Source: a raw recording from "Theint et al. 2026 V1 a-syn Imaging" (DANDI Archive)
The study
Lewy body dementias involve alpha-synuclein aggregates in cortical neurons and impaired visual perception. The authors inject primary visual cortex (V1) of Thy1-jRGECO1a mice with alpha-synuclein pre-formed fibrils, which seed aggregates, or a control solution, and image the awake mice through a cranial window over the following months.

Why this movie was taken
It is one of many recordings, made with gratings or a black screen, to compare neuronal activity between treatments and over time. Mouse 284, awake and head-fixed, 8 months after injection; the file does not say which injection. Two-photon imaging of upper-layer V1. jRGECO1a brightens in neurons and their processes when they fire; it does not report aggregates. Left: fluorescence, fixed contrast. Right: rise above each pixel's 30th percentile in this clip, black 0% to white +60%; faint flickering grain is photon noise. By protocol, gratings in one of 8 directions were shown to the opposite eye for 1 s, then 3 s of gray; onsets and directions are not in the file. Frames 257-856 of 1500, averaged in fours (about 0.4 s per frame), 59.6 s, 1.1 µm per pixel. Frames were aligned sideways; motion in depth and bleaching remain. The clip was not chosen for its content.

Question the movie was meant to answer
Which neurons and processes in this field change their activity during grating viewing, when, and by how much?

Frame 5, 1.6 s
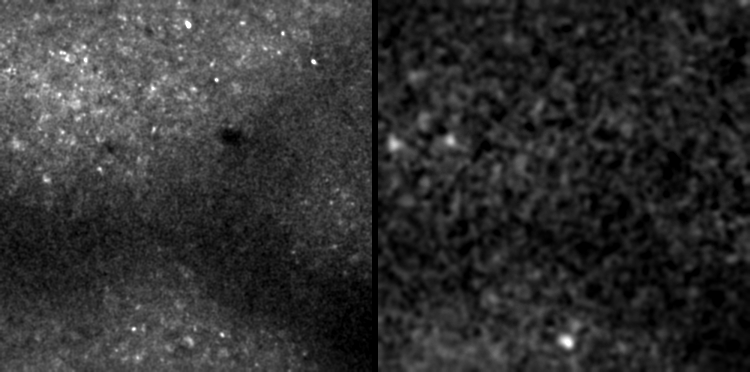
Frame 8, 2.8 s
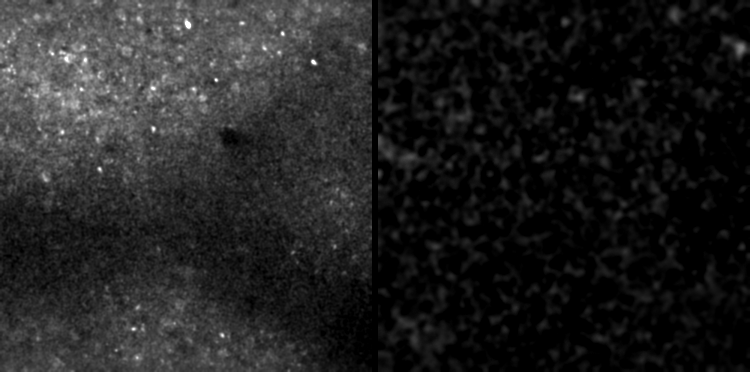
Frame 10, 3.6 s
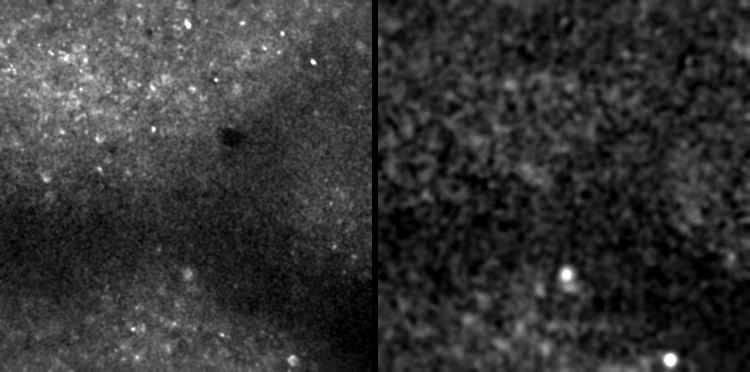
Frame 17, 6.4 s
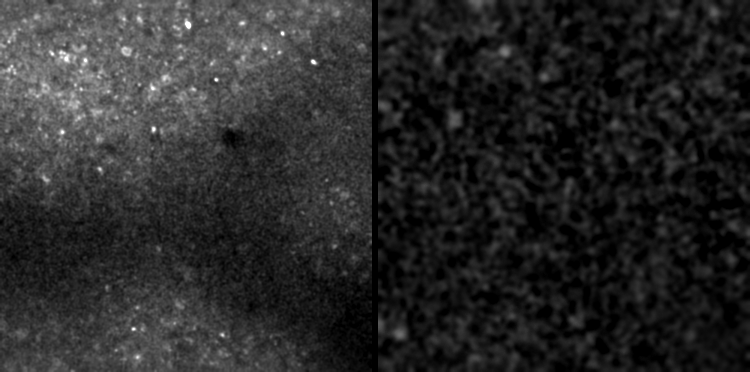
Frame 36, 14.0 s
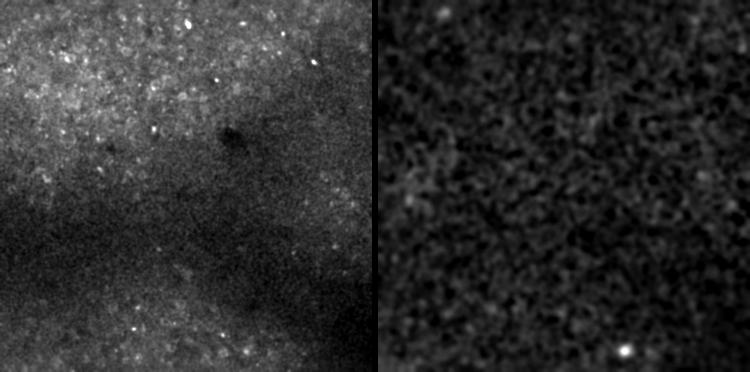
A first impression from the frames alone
A three-cell firing order repeats after 20 s and partly repeats again near 54-56 s. Frames and notes: the soma beyond the band is strong at 1.6 s. A spot at the edge body's site is raised at 2.4-2.8 s, and the edge cell exceeds the ceiling at 3.6 s. The same sites return in the same order at 21.6 s, 22.0-22.4 s and 23.6 s, a lag of about 20 s for each. The last two steps may occur again, with the edge site faint at 54.4 s and the edge cell strong at 56.0 s. Both lags, 20 and about 32 s, are close to whole numbers of 4-s trials (5 and 8). Inference: one stimulus direction may recruit these cells in a fixed order, for instance through different latencies or onset versus offset responses. The notes treat these recurrences cell by cell and do not link the order. Caution: the match was found after the fact, the 54.4 s rise is faint, and the edge body also fires without the others.

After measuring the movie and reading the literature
Three-cell order repeats once; no link shown
Three spots in one mouse's visual cortex lit up in the same order twice, 20 seconds apart, but similar coincidences are about as common as chance in this clip, and each cell's own timing within the 4-second picture rhythm may explain most of the order.

What could not be tested comes first: stimulus times and directions are not in the file, this mouse's other movies show a different field, and a population test cannot see a lone three-cell sequence.

In this awake mouse's visual cortex three separate bodies do light up in the stated order, completely in 2 of the 3 claimed runs: A, B, C at 1.6, 2.4 and 3.6 s, then at 21.6, 22.4 and 23.6 s. B's first event is weak, and at a stricter threshold only the second run is complete. Near 54-56 s A is silent. A's largest event, at 24.4 s, follows C. Compact bodies in background-subtracted traces make an imaging artefact unlikely, though 0.4-s averaging coarsens order and a 60-s excerpt limits repeats.

Is the order a link between cells? Among 64 detected cells, repeated triplets are not clearly in excess: 5 against 8.1 expected (p 0.81), or 51 against 34.7 at a looser threshold (p 0.095). At least 50 other triples repeat in this minute at that threshold.

A plainer source is the trial clock. Activity patterns recur at multiples of 4 s in 3 of 3 grating movies and 0 of 3 black-screen movies. In this movie 5 of 16 testable cells prefer a phase of that clock, against 0 of 50 under black screen. C does so clearly (6 of 6 onsets within 0.8 s of the cycle), B moderately, A doubtfully. Fixed phases predict exactly the orders seen: only the cyclic ones, never the reverse. That this causes the triplet is inference.

Some results go against this reading. Shifts that keep phase reproduce the runs with p 0.08-0.27 in a 2.8-s window, but with p 0.01 and 0.02 in two of three settings in a 4-s window, and the population version reaches p 0.05. Uncorrected for picking cells and settings, these do not establish a chain, but co-recruitment beyond phase is not excluded.

The one-direction account is not supported: trials 20 s apart are no more alike than others (p 0.52), and C has onsets in 6 of 15 cycles.

The preprint could not be read. Recurring sequences in mouse V1, tested against shuffled data, are known (PMC8376248), and in hippocampus the excess over chance shrinks with coarser bins (PMC3689151). Nothing new remains; trial-locked cells are ordinary in V1.

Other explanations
1. One grating direction recruits all three in order (about 7%). For: lag of 5 trials in a trial-locked movie. Against: trials 20 s apart are not alike (p 0.52; that very pair r -0.14), while 12 s (p 0.008) and 32 s (p 0.03) are nominally so. C has onsets in 6 of 15 cycles, more than the roughly 2 that one of 8 directions would give, though untuned or spontaneous firing could add some. A is missing at 56 s. The decisive test, alignment to the stimulus log, cannot be run.
2. A real linked chain or co-recruitment beyond phase, spontaneous or driven by arousal (about 8%). For: the 4-s-window whole-trial shifts (p 0.01-0.02). Against: the population test (p 0.81, 0.095). No behaviour is given, so arousal is not testable.
3. Different onset or offset latencies in each cell, unlinked. This is one way to get the phases in the best explanation; stimulus onsets are unknown, so untested.
4. Chance with no phase effect (about 7%). For: A's phase is doubtful and the phase p values for A, B, C were chosen afterwards. Against: a check cell counts.
5. Imaging artefact (about 3%). Averaging four frames (0.4 s) and the 30th-percentile baseline cannot create compact bodies at different times in local-subtracted traces, but 0.4-s bins coarsen order, and the 60-s excerpt limits repeats. Motion in depth is uncorrected and could affect weak B events near the field edge; field brightness does flicker.

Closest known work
PMC8376248 (opened, passages read): the nearest. Awake mouse V1, two-photon; coactivity tested against circularly shifted data and sequences by seqNMF persisting across days. Same: tissue, method, idea of recurring order. Differs: many neurons, long sessions; here three cells and two runs. Nothing is left as new.
PMC3689151 (opened, passages read): hippocampal CA3 ex vivo; sequences exceed surrogates, and the excess falls with coarser time frames. Differs: 2-ms frames against 0.4 s here.
PMC8643497 (opened, passages read): fibril seeding, S1; raised spontaneous activity and synchrony; no sequences in the passages seen.
PMC3035626 (not opened; abstract opening only): multineuronal patterns in cat visual cortex and stimulus timescales. A lead.

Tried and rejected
- Pooled onset phase-locking over all cells: R(4.0 s) p 0.07 and global p 0.71 in main, and a 2.9-s peak (global p <0.01) in a black-screen movie, so unreliable.
- Population similarity at trial lags: first null (whole-trace shifts) kept each cell's own comb and was invalid; replaced by permuting cut pieces.
- Trial similarity centred at phase 0 redone at 2.8-3.6 s; the phase was picked after a check, so its p values are nominal.
- A fixed 32-s direction cycle: lag 32 s is high in main (p 0.03) and rec_16235807 (p 0.001) but not rec_16235733 (p 0.56); stimulus order unsettled. This corrects a muddled file name in my first draft.
- B failed the automatic detector, was traced by hand and is not in the population counts.
- Cell-by-cell phase tests in all movies and wider windows were added on review.

